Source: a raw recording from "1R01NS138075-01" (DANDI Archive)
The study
The authors imaged calcium activity of anterior cingulate cortex neurons in mice during five days of mirror exposure, and ask which neural circuit mechanisms underlie mirror-induced self-directed behaviour.

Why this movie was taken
It is one of many recordings across mice and sessions. This excerpt was not chosen for what it shows and may be uneventful. A freely moving adult C57BL/6J mouse carried a head-mounted Inscopix nVista one-photon miniature microscope. GCaMP6f brightens as calcium rises in active neurons. Left panel: fluorescence at one fixed contrast. Right panel: the same field as change from baseline, after slight smoothing and subtraction of diffuse background and of each pixel's median in this clip; grey levels run from -2.5 (black) to +20.6 (white) raw units, so dark means below that median. The clip lasts 59.45 s, starting 34 min into a 46 min recording; 171 frames, each averaging 7 raw frames (about 0.35 s per frame), so faster changes are blurred. No motion or bleaching correction was applied, so shifts of the field can mimic signal. Scale is not recorded; orientation may be rotated or mirrored. The file does not mark when the mouse faced the mirror, and its behaviour is not shown.

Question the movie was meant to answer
Which anterior cingulate neurons, if any, change their calcium signal during this minute, when, and where in the field?

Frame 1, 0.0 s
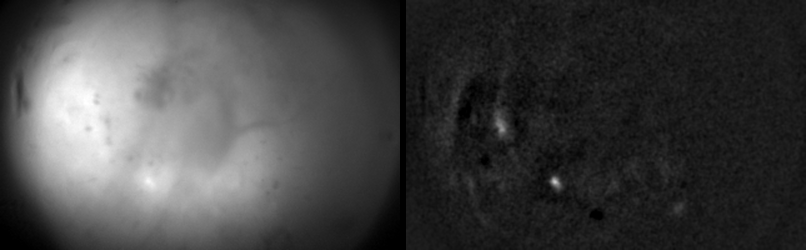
The anterior cingulate cortex is a midline frontal area whose excitatory and inhibitory neurons exchange signals with other cortical areas, thalamus and amygdala, and is linked by other work to attention, affect and monitoring of one's own actions. When a neuron fires, voltage-gated channels admit calcium, which GCaMP6f binds and brightens; pumps and exchangers then clear it, so a short burst typically leaves a glow lasting from several hundred milliseconds to a second or more. The experiment asks which of these cells are recruited during mirror sessions, although behaviour is not visible here.

At the start, activity is sparse. One neuron stands well above its own median, a compact, soma-sized signal coinciding with a bright spot in the raw fluorescence, so it has probably fired recently. A second, broader and elongated signal nearer the brightest tissue may be a deeper, out-of-focus cell or overlapping cells. A third, much fainter one lies far across the field. Small dark patches sit below their medians, perhaps neurons quieter now than in most of the clip; however, the dark and pale arcs near the brightly lit edge could come from a field shift. Most of the tissue is near baseline, which means little change rather than proven silence, since steady firing is subtracted with the median.

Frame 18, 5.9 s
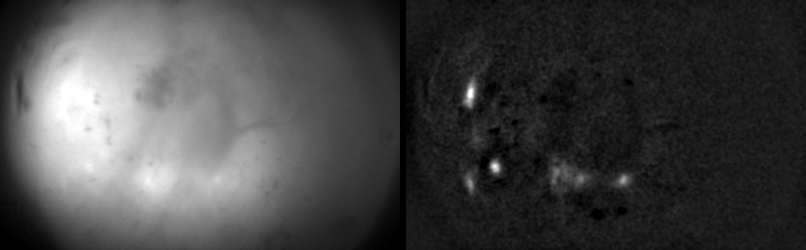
Activity has passed from one small set of neurons to another, with little overlap. The compact neuron already active at the start brightened further by 1.0 s, then faded over about three to four seconds. That is slower than GCaMP6f usually decays after a brief burst, so its firing probably tapered off rather than stopped at once. A close neighbour flared beside it from 2.1 s, peaking near 2.4 s, and then faded too, so two cells were active there. The broad signal noted earlier faded as well.

A second compact neuron, nearer the brightest tissue, rose from about 2.8 s, dipped, then peaked near 4.5 to 4.9 s, probably in two bouts of firing. Two elongated sources at that tissue's edge strengthened more unevenly, the upper one jumping between 4.9 and 5.9 s. Beside the first neuron, a diffuse glow and a separate spot farther along grew together, probably several cells blurred by scatter. These staggered onsets suggest sequential recruitment, though they do not show that one cell drives the next.

Paired light-dark rims on dark spots and the vessel, from about 0.7 to 5.6 s, reveal a field shift, but of no more than about a tenth of a cell's width; the main signals lack such rims and outlast it, favouring real calcium rises.

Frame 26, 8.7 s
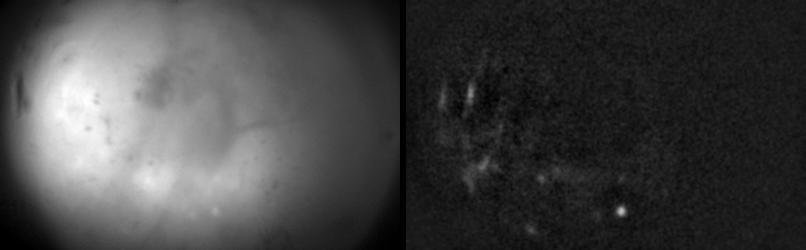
Activity has moved to another small set, including neurons that had been below their medians. Two neighbouring dark spots at 5.9 s, beyond the first neuron, became compact bright sources in the same places: one by 7.0 s, the other from 7.3 s. The first was nearly gone by 8.7 s, while the second brightened until 8.4 s and is now the strongest signal. Both also brighten in the raw fluorescence. This supports the earlier guess that some dark patches are quieter neurons, whose medians include activity elsewhere in the clip.

The earlier set wound down unevenly. The diffuse glow fell soon after 6.3 s, but the second neuron and the upper edge source declined over about two seconds, suggesting continued, weakening firing. A new edge source and a spot beside the glow, the close neighbour of the first neuron, peaked near 7.7 s.

At 8.7 s, an elongated source replaces the dark patch beside the second neuron, exactly where the patch was. The tissue is almost still at that moment, so this is probably the quiet neuron itself beginning to fire rather than motion.

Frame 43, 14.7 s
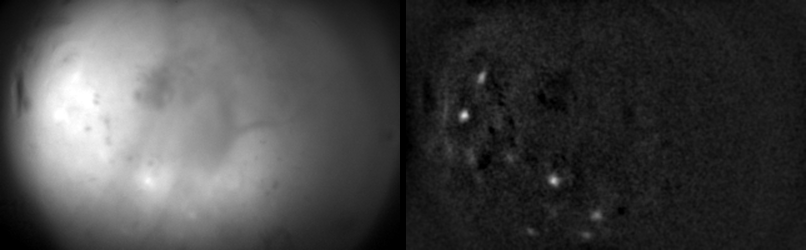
A stronger set of neurons takes over, including the first neuron again, and two of them fire partly together before separating. Near the brightest tissue, two soma-like sources joined by a thin line light up by 9.8 s, the lower one first, and both are intense at 10.8 s. The lower cell then fades faster, but brightens again by 14.7 s while the upper keeps fading, which favours two neurons with separate spiking. The middle of the line was glowing before either cell fired and only fades from then on, so it is mostly the elongated edge source from 5.9 s winding down; only short stretches next to each soma rise with that soma, perhaps neurites or glare.

The first neuron jumps up again by 10.5 s from a diffuse glow, clear in the raw fluorescence too, declines over about three to four seconds and turns up slightly near 14.7 s, suggesting tapering then renewed firing. A small source at the far margin flares to a strong peak near 9.8 s and decays slowly. The neuron strongest at 8.7 s has dropped below its median by 11.9 s; an elongated source beside it peaks near 12.2 s. Dark patches at 14.7 s lie over fixed dark spots and vessel while the whole field brightens slightly, so not all are quiet neurons.

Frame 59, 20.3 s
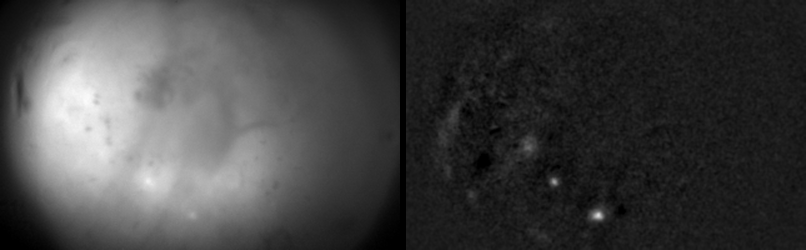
Individual neurons now fire again rather than a wholly new set taking over. The first neuron, still fading at 15.7 s, jumps to a strong peak by 17.5 s and declines over about three seconds, so a fresh burst probably added calcium before the earlier load had cleared.

Two neighbours beyond it alternate. The one below its median at 14.7 s, probably the neuron strongest at 8.7 s, lights up at 16.4 s, is almost gone by 17.5 s and is dark again at 18.5 s, as expected of a brief burst. Its neighbour wanes, then climbs from a dim glow at 19.2 s to the strongest signal at 20.3 s, so the two spike separately.

Both neurons of the joined pair fade. Two elongated sources near the bright tissue appear at 18.5 s and soon fade; nearby streaks along its edge leave motion possible. A diffuse source at 20.3 s may be deeper cells. One dark patch persists throughout, favouring a quiet neuron over a passing shift.

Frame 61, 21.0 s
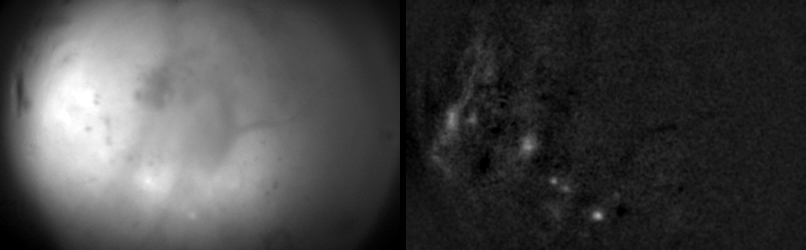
Activity shifts toward the bright-tissue edge as the recently active neurons wind down. Between 20.3 and 20.6 s an elongated source there brightens sharply, and a thin streak running away from it becomes visible; both persist at 21.0 s. The source could be a neuron, or several overlapping ones, and the streak a neurite with rising calcium. The sampling is too slow to show any direction of spread. The tissue hardly moves over these frames, but the whole field brightens by nearly 5%; that is far too little to produce the source, though it may add to the faint streak.

The diffuse source rises steadily and develops a brighter core, which favours continuing calcium entry in one main cell, perhaps blurred by depth. The strongest neuron dims after its 20.3 s peak and the first neuron keeps fading, consistent with weakening firing and calcium clearance. Faint spots beside the first neuron and beside the edge source are distinct only at 21.0 s, so they are tentative new activations.

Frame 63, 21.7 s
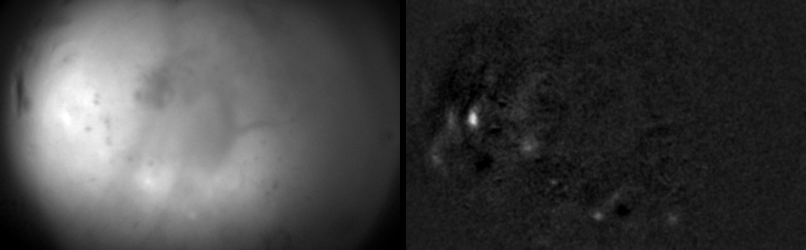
One neuron now fires strongly while most recently active cells wind down. The faint spot beside the edge source, tentative at 21.0 s, brightens at 21.3 s and is the strongest signal by 21.7 s. It stays compact and in place, and its brightening is visible in the raw fluorescence, so it is very probably a single neuron still adding calcium faster than it clears it, most likely during a burst.

The neighbouring edge source dims over the same frames, so the two are not simply sharing one signal. Its long streak vanishes as the whole field's light falls back, with the tissue almost still, so the streak cannot be assigned firmly to neurite calcium. The diffuse source and the neuron strongest at 20.3 s also fade, consistent with declining calcium entry and continuing clearance. The tentative spot beside the first neuron is lost, so it was not a sustained activation.

Farther out, a faint source appears at 21.3 s and persists, possibly another neuron. An elongated source near the dark neuron rises briefly, then weakens, while that neuron remains below its median.

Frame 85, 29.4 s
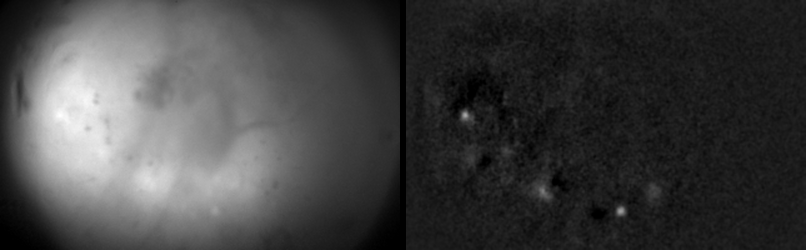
Neighbouring neurons take turns rather than firing together. Beside the brightest tissue, the neuron strongest at 21.7 s keeps its calcium high through about 24.1 s, so its firing probably continued before tapering by 25.5 s. A cell touching it, at the site of the joined pair's lower cell, is clearly active by 26.9 s and dominates at 28.0 s, while the first shrinks to a faint flank. The two maxima sit in separate fixed places, which favours two neurons over one moving cell. The pair's upper cell stays quiet, so these two do not always fire together. The lower cell has dimmed by about half at 29.4 s.

The alternating neighbours beyond the first neuron swap again: the dark cell recovers toward its median by 24.1 s, is compact and bright at 25.2 s and flares again near 27.3 and 29.4 s, probably through repeated bursts, while its neighbour goes dark. The first neuron's own site falls below its median from about 22 s, and a separate cell next to it fires briefly, peaking near 26.2 s.

A broad glow beside the persistently quiet neuron appears at 28.0 s and has mostly faded by 29.4 s, perhaps deeper cells. Fine light-dark texture at 23.1 s suggests a brief field shift, but these main signals outlast it.

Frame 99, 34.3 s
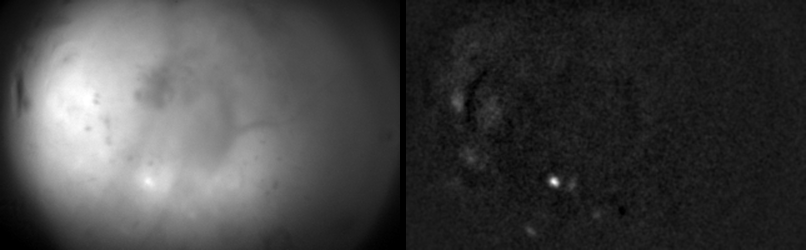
Neurons below their medians now become active while the earlier set winds down. The alternating neighbours swap again: the bright cell fades soon after 29.4 s and is dark by 32.5 s, when its partner is lit; the partner then weakens. This repeated, opposed timing fits separate spiking, though it does not prove mutual inhibition.

Two other dark patches also light up in place. Near the brightest tissue, the persistently quiet neuron flares at 32.5 s and is dim by 33.6 s, probably a brief burst; it glowed in the same place at 8.7 s and the tissue is nearly still now, so motion is an unlikely cause. Farther along, the first neuron, below its median since about 22 s, lights up again from 33.2 s, peaks at 33.9 s and is still the strongest signal at 34.3 s, clear in the raw fluorescence too, so it has fired a fresh burst after more than ten seconds of quiet. A fainter neighbour preceded it at 32.5 s.

The strong edge neuron, the lower cell of the joined pair, fades by 31.1 s. The small source at the far margin that flared near 9.8 s returns and lasts from 30.1 to 34.3 s, which favours sustained firing.

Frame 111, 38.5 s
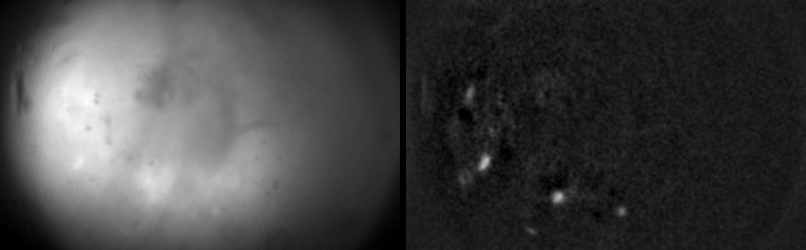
Calcium activity passes again to a mostly different set of neurons. The first neuron, strongest at 34.3 s, dims steadily and is nearly lost by 37.1 s, consistent with firing that tapered or stopped while calcium was cleared. Nearer the brightest tissue, a compact neuron brightens by 35.0 s and fades over the next second or so, probably after a brief burst. The small sustained source instead strengthens to a peak near 35.7 s, then declines slowly.

An elongated source near the bright tissue switches on between 36.4 and 37.1 s, dips, then brightens again by 38.5 s. It is the neuron that was persistently dark and flared at 32.5 s. It stays in place and shows in the raw fluorescence, so a second burst is likely. Of the alternating neighbours, the dark cell flashes briefly near 36.7 s, recovers by 37.8 s and is bright from 38.1 s, while its partner is at or below its median.

Another compact neuron appears only at 38.5 s, close to but distinct from the first neuron. A source in the bright tissue, at the site of the edge source seen at 5.9 s, brightens over the same frames while the tissue is nearly still, so it is probably real calcium; the arcs near the edge follow small changes in the whole field's brightness as much as motion.

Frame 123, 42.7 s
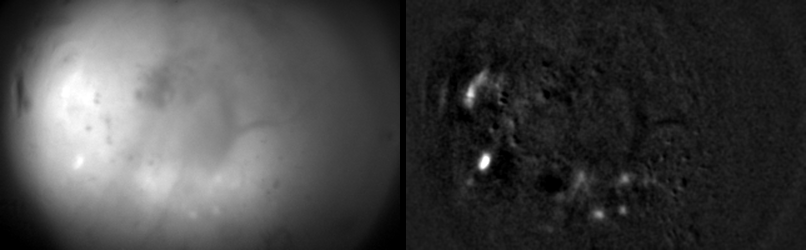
One neuron near the brightest tissue fires in repeated bouts, while the alternating neighbours break their pattern. The elongated neuron bright at 38.5 s strengthens at 38.8 to 39.2 s, weakens by 40.6 s, then climbs to its strongest signal at 42.0 to 42.3 s, clear in the raw fluorescence. The new rise from a partly decayed level suggests a further, stronger burst. A thin process runs from it when it is strongest, at 38.8 and 42.0 s, possibly a neurite; it is a different cell from the joined pair, which lies farther along the bright tissue. An adjoining source peaks near 39.5 s but fades while this neuron recovers, so it is probably another cell.

Of the alternating neighbours, the active one dips at 39.5 s, brightens again to a peak near 40.9 s and stays lit through 42.3 s. Its dark partner lights up from 40.6 s, and the two are active together, so one firing does not require the other to be silent.

The compact neuron first seen at 38.5 s persists, confirming it, and dims as several neighbours glow. The bright-tissue edge source fades, then returns from 42.0 s, before the paired rims become obvious, and strengthens further by 42.7 s, so renewed calcium entry is likelier than motion.

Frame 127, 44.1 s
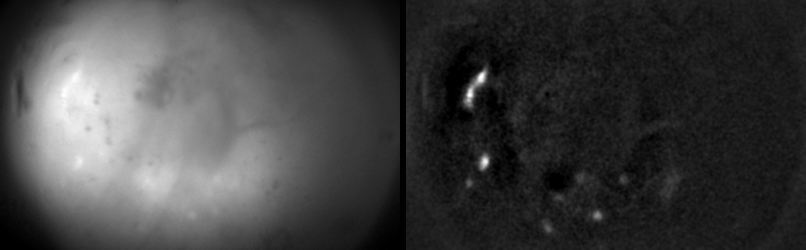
Activity shifts toward the source in the brightest tissue, while the neuron that dominated at 42.7 s winds down. The source intensifies and extends along a curve: its lower part, the edge source, is already bright at 42.7 s, and its upper part catches up by about 43.4 s. Both stay strong at 43.7 and 44.1 s, after the paired rims have largely gone, as expected of a real calcium rise. The upper part sits at the site of the joined pair's upper cell, while the pair's lower cell stays dark. The separate swellings and staggered rise therefore suggest at least two neighbouring neurons, and that the upper cell can be active with different partners. The curve's dark surround is probably left partly by background subtraction rather than inhibition.

The elongated neuron shrinks and dims steadily, consistent with firing that has tapered while calcium is cleared. Of the alternating neighbours, the one that lit up second strengthens to about 43.4 s and remains active but weaker, while the other fades toward its median. A small spot beyond them and a diffuse source farther out emerge from 43.7 s, perhaps a newly firing neuron and deeper cells.

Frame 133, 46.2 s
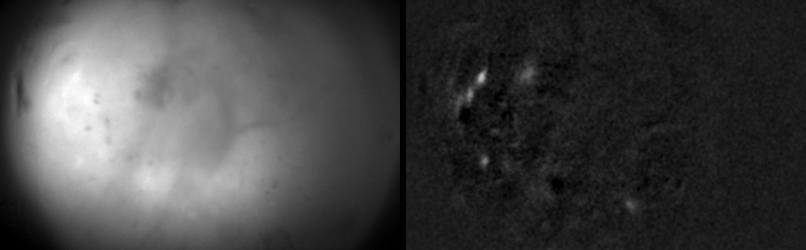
Most of the active set is winding down together, with only a few new sources emerging. Both halves of the curved source and the elongated neuron below it dim from about 44.8 to 46.2 s, as expected when firing tapers and calcium is cleared. The curve's lower part fades faster than its upper part, leaving two separate swellings. This favours two neighbouring neurons over one uniformly active cell.

Among the compact cells farther along, a small source flares at 44.8 s and is nearly gone by 45.8 s, probably after a brief burst, while the others fade. A different cell beyond them emerges at 45.8 s and strengthens by 46.2 s. A diffuse source inward from the curve appears at 44.8 s and persists, perhaps a deeper neuron.

Paired rims on fixed dark spots show a field shift, strongest near 45.5 s. The dark patch below the curve, however, marks the lower cell of the joined pair, which has been below its median since about 37 s through still and shifting frames alike, so a quiet neuron explains it better than motion.

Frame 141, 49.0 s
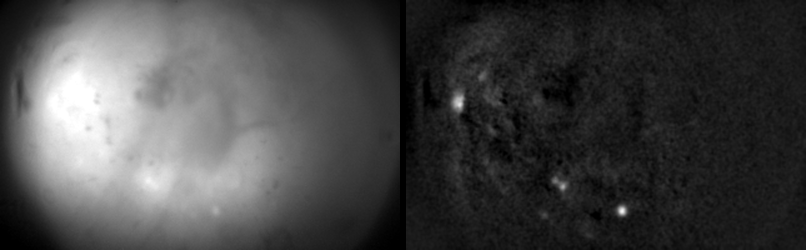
Activity shifts to a new set of neurons as the earlier sources fade. At the outer edge of the brightest tissue, a weak glow beside the curve's lower part grows from about 46.2 s, then jumps into a compact, intense source at 48.6 s. The slow rise then jump suggests weak firing before a strong burst, though the pre-glow may come partly from another cell. The curve itself and the diffuse inward source keep dimming, consistent with calcium clearance.

Far along the field, the cell that emerged at 45.8 s is overtaken from 46.5 s by an adjoining compact neuron, which is one of the alternating neighbours. It dips at 47.9 s and rebounds by 48.6 s, clear in the raw fluorescence too, so renewed firing is likely. Its partner stays below its median.

The first neuron, dark since about 39 s, recovers from 47.6 s and lights up briefly in place at 48.6 s, joined at 49.0 s by a touching spot that is probably a neighbouring cell. The first neuron can therefore still fire, though far more weakly than before. Broad mottling at 49.0 s comes mainly with a sudden brightening of the whole field, but both spots are compact and the first preceded it.

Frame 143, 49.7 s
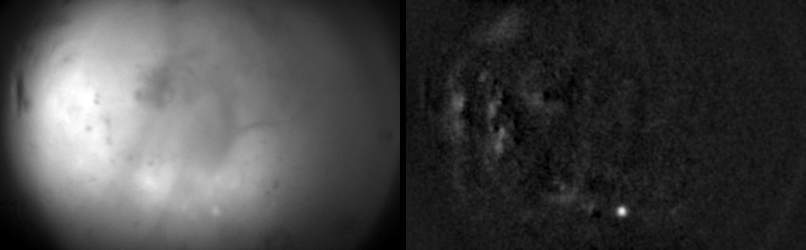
Most of the newly active neurons fade within about a second, while one far cell keeps firing. The edge neuron dims sharply by 49.3 s and is a faint remnant by 49.7 s. Its signal halves in about one second, quicker than the slow fades seen earlier, so its burst probably stopped abruptly and calcium was cleared without much new entry. The first neuron and the spot touching it stay visible together, but weaker, at 49.3 s and are largely lost by 49.7 s, as after a brief shared activation.

The far compact neuron, one of the alternating neighbours, instead dims at 49.3 s and recovers by 49.7 s, so calcium entry is probably continuing. Its partner stays below its median.

Two elongated patches strengthen in the bright tissue by 49.7 s. They do so as the whole field is dimming again and the tissue moves little; the lower one also sits where a neuron fired near 18.5 and 39.5 s, so it is probably starting real calcium entry, while the upper, beside a dark spot, is less certain. A broad glow beyond them is new at 49.7 s, perhaps deep cells or neuropil, and remains tentative.

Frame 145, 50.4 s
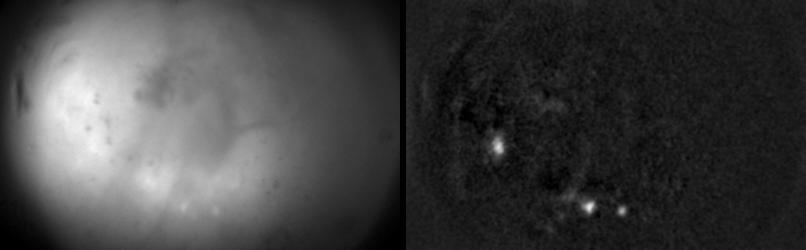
Two neurons switch on together within about 0.7 s while the far compact neuron winds down. In the brightest tissue, the lower part of the elongated patch brightens by 50.0 s and condenses into a strong, soma-sized source by 50.4 s, so the patch marked the start of real calcium entry. It is the cell that adjoined the elongated neuron near 39.5 s. The rest of that patch and its neighbour fade.

Beside the far cell, another neuron rises from a faint glow at 49.7 s to a strong compact signal at 50.4 s, also visible in the raw fluorescence, so a burst is likely. It lies next to, but apart from, the partner of the alternating neighbours, whose own site is still dark, so it is a newly recruited cell. The far cell, the other alternating neighbour, dims stepwise, consistent with tapering firing and calcium clearance. Such overlap could reflect shared input or coincidence. The broad glow disappears, so it was not sustained activity.

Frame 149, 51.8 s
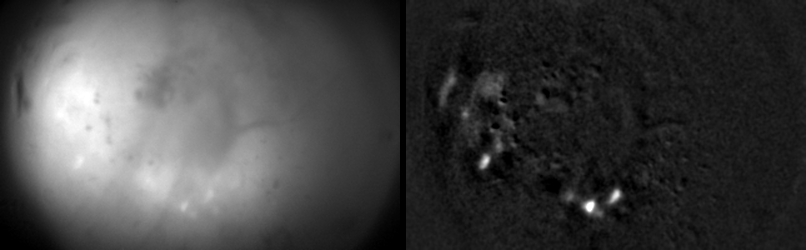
Activity hands over between close neighbours at two sites while one neuron keeps firing. In the brightest tissue, the soma-sized source of 50.4 s fades over about a second, while the elongated neuron that dominated at 42.7 s rises again just beyond it, from a faint spot at 50.7 s to a strong signal by 51.4 s. Both keep their places while their brightness reverses, and the rising cell shows in the raw fluorescence, which favours two neurons spiking at different times over one moving cell.

Farther along, the far compact cell fades and an elongated neighbour lights up from 51.1 s, also visible in the raw fluorescence. The neuron beside them brightens further and stays intense, so calcium entry has probably continued through repeated firing. A touching spot, the partner of the alternating neighbours, begins to glow by 51.8 s.

Paired rims on fixed dark spots grow from 51.1 s, revealing a field shift. A rigid shift of this size would barely alter the curved streak near the field's edge or the broad glow beside it, so these are more likely active cells blurred by depth or by the lens margin, though a change of focus remains possible.

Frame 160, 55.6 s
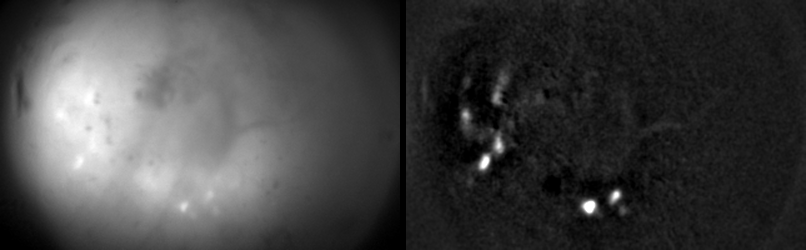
The close neighbours by the brightest tissue hand over activity again, in the same order, while the strongest far neuron fires in two large bouts. The lower, elongated cell, bright at 51.8 s, fades to a dim remnant by 54.2 s. Its upper neighbour, the soma-sized source of 50.4 s, recovers from 53.9 s and peaks near 54.9 s; the lower cell then climbs back by 55.6 s, clear in the raw fluorescence. This supports two separately spiking neurons. Two repeats could reflect staggered input or chance, and do not show that one drives the other.

Another compact neuron in the bright tissue, faint at 51.8 s, surges by 52.5 s and stays active for over two seconds, so its firing was probably prolonged. It is the lower cell of the joined pair, now firing without its upper partner. An elongated source nearby brightens too, but the dark spots beside it leave motion possible.

Farther along, the strongest neuron peaks near 52.8 s, loses more than half its signal by 54.6 s and rebounds fully by 55.6 s. Its elongated neighbour is lowest near 52.8 s, then peaks near 53.5 and 54.9 s. These different time courses favour separate bursts. The alternating partner touching the strongest neuron also flares, peaking near 52.5 s, and fades.

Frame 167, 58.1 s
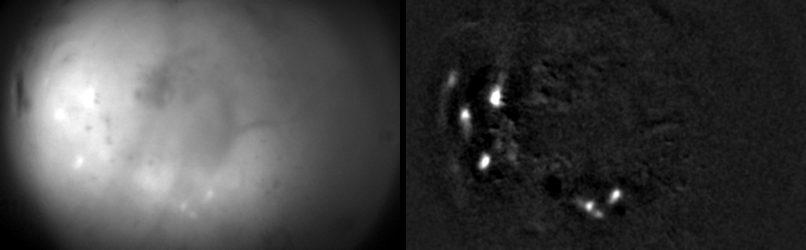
Activity shifts back toward the brightest tissue as the strongest far neuron winds down. That neuron declines steadily from its 55.6 s peak to about half by 57.4 s, so its firing probably slackened while calcium was cleared. The small source touching it, the alternating partner that flared at 52.5 s, brightens again from 56.7 s and peaks near 57.4 s, a fresh burst in a separate cell. Their elongated neighbour dims until about 57.0 s and recovers by 57.7 s, again on its own time course.

Two bright-tissue sources rise separately. The upper one fades until 56.3 s, jumps by 57.4 s and becomes compact and strong by 58.1 s, so a burst is likely despite the dark spots beside it. The other holds an even, elongated glow until its upper end, the joined pair's lower cell, condenses from 57.7 s, probably one soma activating over an overlapping cell or process. Of the close neighbours, the upper fades while the lower stays high until about 57.4 s and then declines slowly, suggesting continued firing. Rims on fixed dark spots grow to their largest of the clip near 57.4 s, but a rigid shift does not account for the outer curved streak, which may be a blurred cell.

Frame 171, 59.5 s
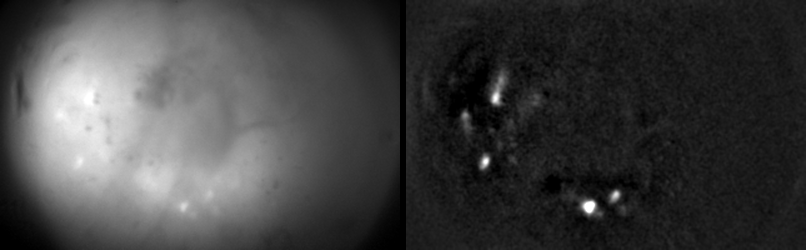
One far neuron fires strongly again while most bright-tissue neurons wind down. It is probably the cell whose long run slackened by 57.4 s: still moderate at 58.8 s, it jumps by 59.1 s and is the strongest signal at 59.5 s, also visible in the raw fluorescence, so a fresh burst is likely. Its elongated neighbour dims meanwhile, again on separate timing.

In the bright tissue, the upper neuron fades from 58.4 s as a streak leading from it becomes clearer, perhaps a neurite or an overlapping cell, though shifting tissue may contribute. The condensed soma beside it declines by 58.8 s, leaving the elongated glow, which supports two overlapping sources. The lower close neighbour stays bright, so calcium entry probably continues. A small spot beside a persistently dark patch lasts only from 58.4 to 58.8 s, possibly a brief burst.

Across the minute, shifting, sparse sets of neurons were active, mainly in the bright tissue and the far cluster; their relation to mirror behaviour cannot be judged here.

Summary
Cingulate neurons take in calcium through voltage-gated channels when they spike, then pump it out; GCaMP6f reports the balance, not individual spikes. In other cortex, most single spikes go undetected under population-imaging conditions [PMC8060029], so a flat signal is not proof of silence. Small, changing sets of neurons were active throughout the minute, mainly in the brightest tissue and in a band of cells leading away from it.

The first neuron was active at 0 s, burst again near 10.5, 17.5 and 33.9 s, and flared weakly at 48.6 s. A joined pair near the brightest tissue lit up at 9.8–10.8 s. Neighbouring cells in the band traded activity around 16–20 s and 24–32 s, then fired together near 41–43 s. An elongated neuron, below its median for most of the first 32 s, dominated at 42.0–42.7 s, followed by a curved source in the bright tissue until about 46 s. One of the traded neighbours was strong at 46.5–51 s, and a newly recruited far neuron was the strongest of the band from 50.7 s on. Bright tissue and band were both active at 59.5 s.

Many signals rose within about a second and roughly halved in one to two, consistent with bursts followed by tapering firing and calcium clearance. Field shifts were no more than about a tenth of a cell's width; they explain the rims on dark spots but not the main signals, whereas brief brightening of the whole field makes some faint tissue-edge arcs unreliable.

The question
The movie answers this partly. Neurons clearly change their calcium, with compact, fixed sources also visible in the raw fluorescence. The first neuron is active at 0 s, one neighbour in the band at 21.0 s and the other at 49.7 s. The elongated neuron near the bright tissue is active at 42.7 s and again, at the same site, at 51.4 s and from 55.3 to 59.5 s, when a band neuron is strongest.

Exact cell number and identity remain uncertain because of overlap, scatter and depth. Little change appeared across the opposite side of the field. A second-session recording from the same mouse is quiet there too, so poor expression or focus could hide activity. Without behaviour or mirror timing, nothing here links these neurons to self-directed behaviour.

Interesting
1. Two band neighbours show opposite states at 21.0 and 49.7 s, yet both are active at 40.6–43.4 s. Their opposed timing over the minute is weak, and time-shifted traces match or exceed it in about 7% of cases, so chance is not excluded and strict mutual inhibition is unlikely. I am fairly confident of separate activity, but not of its cause. Longer motion-corrected traces, then paired recordings in slices, could test this.

2. The first neuron is active for most of the first 21 s, but then only in short bursts at 33.2–35.7 and 48.6–49.3 s, with long spells below its median between. Its firing may have declined with behavioural state. My confidence is moderate: light over the whole field fell only a few percent and the site stays in place, so bleaching and drift are poor explanations, but one minute is short. Traces from the full session, aligned to behaviour video, could show whether it recovers.

3. Cells in the bright tissue seem to change partners. The joined pair's upper cell fired with the lower cell at 10 s, but with a neighbouring edge source at 43 s; the lower cell fired without the upper near 28 s and 53 s. The thin line between the pair at 10 s was mostly that edge source fading, not a clear neurite. Each cell may be drawn into different groups by different inputs, or firing may simply overlap by chance. My confidence is moderate for the sites and low for any grouping. Two-photon imaging of the same cells over many events could resolve it.

